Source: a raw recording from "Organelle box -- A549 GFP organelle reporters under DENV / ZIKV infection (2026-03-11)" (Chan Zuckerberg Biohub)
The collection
Live A549 human lung adenocarcinoma cells, each well carrying one GFP-tagged organelle marker (MAP1LC3B, LAMP1, PNPLA2, RPL36, EDC4 or GOLGA2), imaged in 3D every 6 h in two uninfected replicate wells, a Dengue-virus well and a Zika-virus well, so that organelles can be compared across conditions. For EDC4 there are 9 Zika fields (D5), 9 Dengue fields (C5) and 17 uninfected fields (A5, B5). Nobody chose this field for what it shows; it may be uneventful.

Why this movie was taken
It is one field of the Zika well, D5. Left panel: GFP-tagged EDC4, a P-body marker, as a maximum projection that may not span the whole cell depth, shown with gamma 0.7; the brightest parts can saturate. Right panel: label-free phase reconstructed from brightfield, one plane, same field. Spinning-disk confocal, 0.353 µm per pixel. Four frames, at 0, 6, 12 and 18 h after the first; filming began a few hours after virus was added, dose not given. No channel reports which cells are infected. Cells can move, divide or detach unseen between frames. Bleaching, drift and focus are uncorrected. Fields of one well may overlap and are not independent replicates.

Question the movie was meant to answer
Does the EDC4-GFP pattern, or the cells' number, shape or appearance in phase, change over 18 h in a Zika-virus-exposed well, and if so, in which cells and when?

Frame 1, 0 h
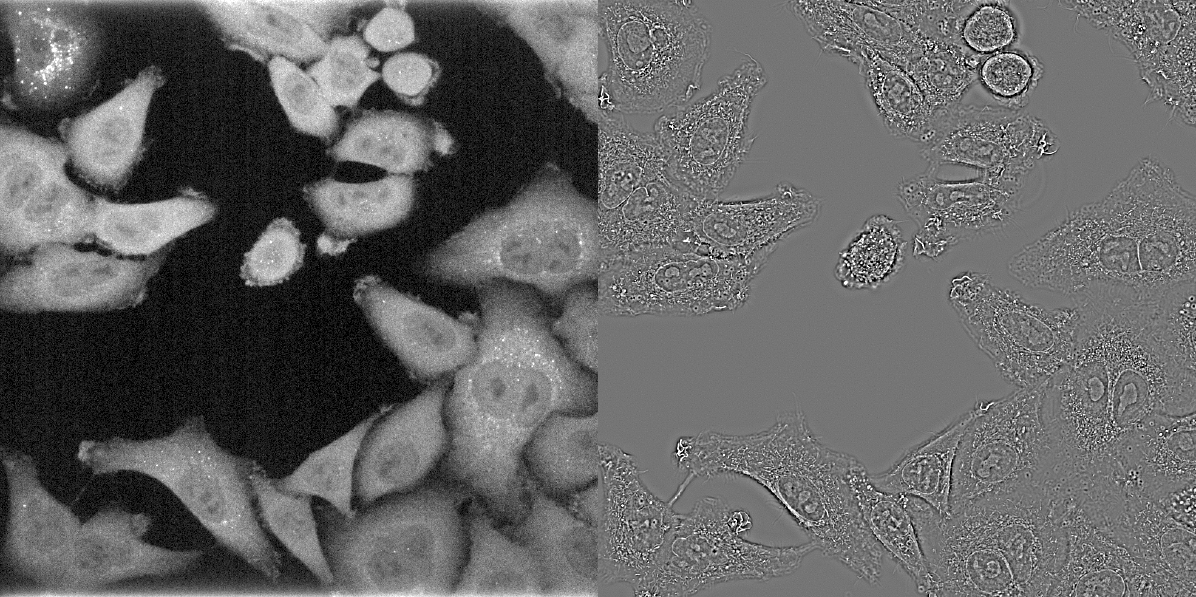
These A549 lung carcinoma cells carry GFP-tagged EDC4, a scaffold that links the decapping enzyme DCP2 to its activators. EDC4 exchanges between a dispersed cytoplasmic pool and P-bodies, condensates of mRNA with decay and translation-repression proteins. Zika's RNA genome is translated and copied on remodelled ER. Other flaviviruses differ in their effect on P-bodies: West Nile virus draws components to its replication sites and dengue reduces P-bodies, whereas yellow fever RNA that stalls the exonuclease XRN1 gathers in them [PMC6513825]. The experiment asks whether EDC4 redistributes, and whether cells round up or die, as infection proceeds.

A few hours after virus addition, most cells are spread in islands with open substrate between them, with intact nuclei and distinct nucleoli in phase. EDC4 is mostly diffuse, but P-body content varies widely. The corner cell holds large, bright perinuclear puncta and a broad binucleate cell has many small ones. The large cell above it has a perinuclear set, and the lower-left cell bordering the gap and the lone round cell each hold several discrete puncta; most others have few. These are probably P-bodies, but such variation could precede infection, and nothing identifies infected cells.

Two adjacent smooth, round cells may be in or just out of mitosis, and two flattened cells facing each other across a gap may be sisters. The lone, ragged-edged round cell could be dividing, poorly attached or dying. Rounded cells look brighter probably because they are thicker, not because they contain more EDC4.

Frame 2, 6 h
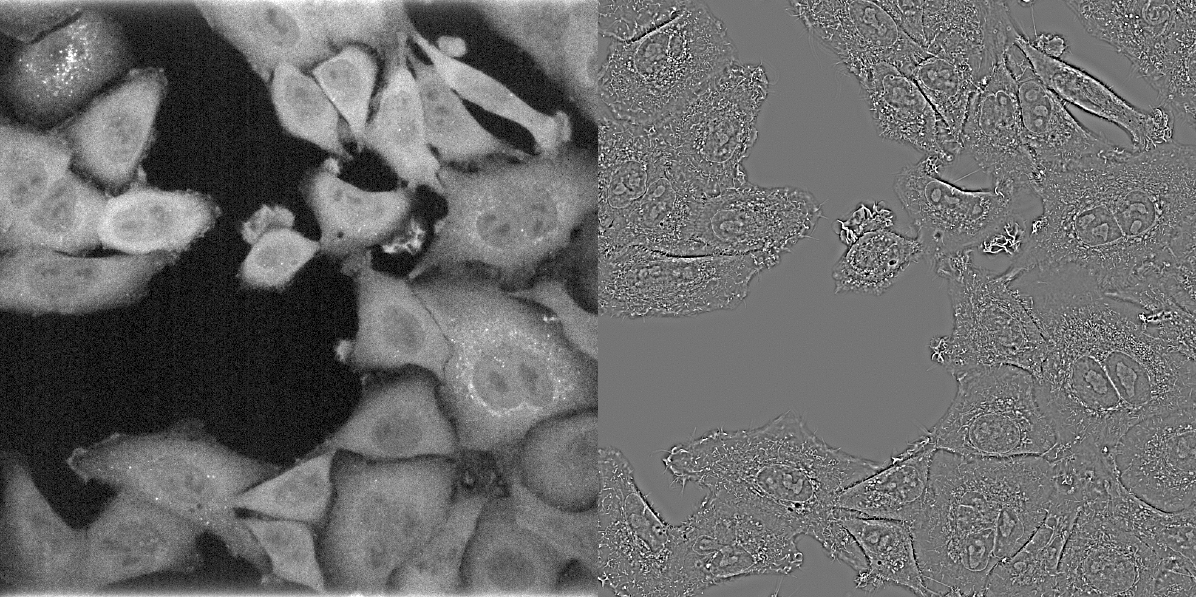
The cells spread, migrate and make contacts over these 6 h, raising their cover of the field from about 60 to 73%, with no clear sign of a virus-driven decline. The two smooth round cells are gone as such, and the cluster beside them has gained flattened, elongated cells in similar total number. The pair most likely re-spread, supporting the idea that they were in or just out of mitosis, although 6 h gaps leave identities uncertain. The lone ragged cell now extends a point to its neighbour, which makes dying less likely. Next to it and the neighbour lie crumpled, EDC4-positive folds, probably ruffles or retracted edges, though shed fragments are possible.

EDC4 is not globally redistributed. The corner cell keeps its large puncta and the broad binucleate cell its many small ones, so these look like persistent cell-to-cell differences rather than a new response. In the lone cell, the large cell above the binucleate one and the lower-left gap cell, fewer bright puncta remain than at 0 h. Three uninfected fields also end this interval with fewer bright puncta or no more than before, so the fading need not be viral; changing cell thickness and focus could contribute. One cell has a small EDC4-free hole, perhaps a vacuole, too isolated to attribute to Zika. Infection may still be early, or many cells uninfected.

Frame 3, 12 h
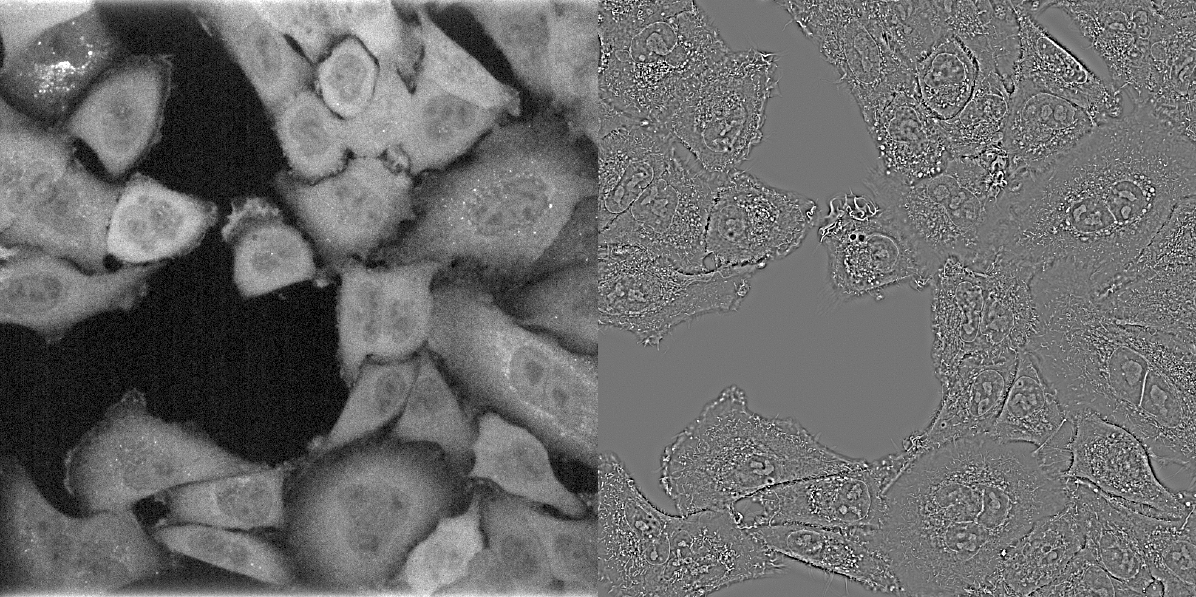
The cells are still growing and closing gaps, with no visible wave of rounding or loss. Below the gap-edge cell, two smaller cells with smaller nuclei now sit side by side where one stood at 6 h, so it probably divided. The gap-edge cell itself now seems to hold two closely apposed nuclei, which could mean recent mitosis without separation or overlapping cells. The curved cell has spread to meet its neighbours, and its EDC4-free hole is no longer evident, so it was not a growing vacuole. The lone cell has flattened around an intact nucleus and carried its folds along, which favours attached membrane over shed fragments. A few small vacuole-like bodies lie beside them.

EDC4 changes in opposite directions in neighbours: the broad binucleate cell shows fewer, fainter puncta, while the large cell above it again holds discrete bright ones after fading at 6 h. P-bodies may be remodelling with cell cycle or stress, though focus could contribute. The corner cell keeps its large puncta. Over the rest of the field, bright puncta are now less than half as dense as at 0 h, but three uninfected fields fall at least as far over the same time. The decline is therefore more likely tied to culture conditions, cell density or imaging than to Zika.

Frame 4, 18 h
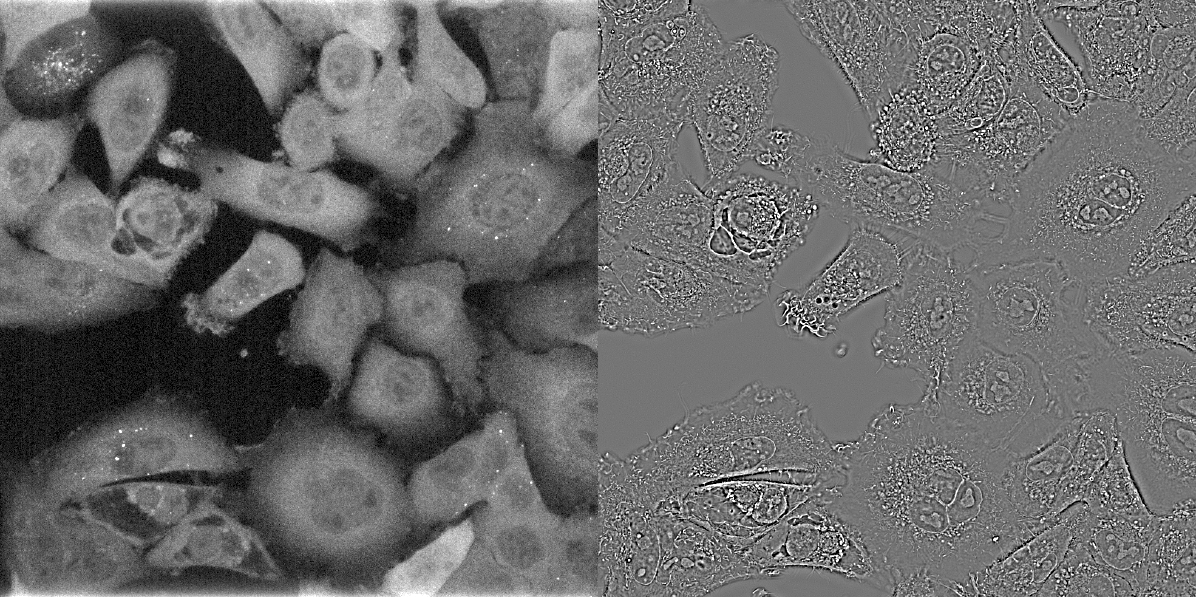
Three cells have now developed large cavities that largely exclude EDC4, the first marked change in cell structure. One, at the end of the left-hand island, was smooth at 12 h; its rounded centre is now ringed by cavities outlined in phase. In two adjacent cells of the lower-left cluster, EDC4 is squeezed into strands and patches around the nucleus, and the largest cavity covers about 200 µm². The cavities keep more signal than bare substrate, so they probably lie within cells rather than being gaps. In other Zika-infected cells, ER-derived vacuoles can lead to paraptosis-like death [PMC6971992]. Another field of this well also gains cavities, in at least six cells, over the same interval, a third shows none clearly, and three uninfected fields show none. That strengthens infection as a cause, although without an infection marker stress remains possible. In the left-island cell, the centre keeps the nucleus and granule cluster it had at 12 h and no second nucleus shows in the rim, so engulfment of a neighbour is unlikely. None has visibly detached, and most neighbours look healthy.

Elsewhere P-bodies change cell by cell. The lone cell goes from about one punctum to several, the large cell above the binucleate one keeps fewer, brighter puncta, and the lower-left cell bordering the gap gains some. The broad binucleate cell, now partly out of view, shows almost none. This argues against general P-body loss, though focus could contribute. The gap-edge group has rearranged, so whether its two-nucleus cell divided remains unresolved.

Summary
EDC4 scaffolds the mRNA-decapping machinery, exchanging between the cytoplasm and P-bodies, so its pattern could report infection-related changes in mRNA handling. From 0 to 12 h the cells spread, migrated and narrowed the gaps, raising their cover of the field from about 60 to 78%. Two round cells seen at 0 h were gone as such by 6 h, most likely re-spread after mitosis, and one lower cell had probably divided by 12 h. EDC4 stayed mostly diffuse, and P-body content differed from cell to cell: the corner cell kept large perinuclear puncta throughout, while the broad binucleate cell's many small puncta faded by 12 h and were almost gone at 18 h, when it was partly out of view. The large cell above it, the lone cell and the lower-left gap cell lost bright puncta early and regained them by 12 or 18 h. The main structural change came between 12 and 18 h, when three cells developed large EDC4-poor cavities. Zika-induced, ER-derived vacuolation, known from other cells [PMC6971992], could explain them, as could stress. There was no general rounding or cell loss.

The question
Partly. Outside the corner cell, bright EDC4 puncta became less than half as dense from 0 to 12 h, then recovered slightly by 18 h. Three uninfected fields fell at least as far by 12 h and further by 18 h, so there is no sign of Zika-driven P-body loss; if anything, more bright puncta remain here, as in two other Zika fields. Cell shape and phase appearance changed clearly in three cells, one at the end of the left-hand island and two adjacent in the lower-left cluster, between 12 and 18 h. There EDC4 was pushed into strands, probably by the cavities rather than by a change in P-bodies. A second field of this well gained similar cavities over the same interval, a third showed none clearly, and three uninfected fields showed none. The cavities are therefore associated with the Zika well, but with one well and no infection marker they cannot be proved viral. Cell number did not visibly collapse, though movement prevents an exact count.

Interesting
1. The left-island cell had bright cytoplasm around its nucleus at 6 and 12 h, before its cavities appeared. This might be early ER or cytoplasmic reorganisation, or simply a thicker cell. Low confidence. Its own nucleus and granules appear to sit inside the ring of cavities, which makes engulfment unlikely. Image an ER marker and EDC4 in 3D at short intervals, then stain for Zika envelope or NS proteins.

2. The corner cell combines large puncta with a relatively dim diffuse pool. More EDC4 may be condensed there, perhaps through stress or low translation, or it may express less tagged protein. Two cells in another field of this well look similar at 0 h, and all three had the pattern from the first frame, so it need not follow infection. The pattern is clear, its cause uncertain. Co-stain DCP1A and G3BP1, measure total EDC4-GFP through the volume, and use FRAP to test exchange.

3. Several large cells hold two or more nuclei: two on the right remain binucleate, and a large lower cell shows three at 12 and 18 h. Failed cytokinesis or fusion could produce this. Uninfected fields contain such cells too, so the virus is not needed. Fairly confident in multinucleation, not in its cause. Stain DNA and membrane, and compare frequencies across wells.

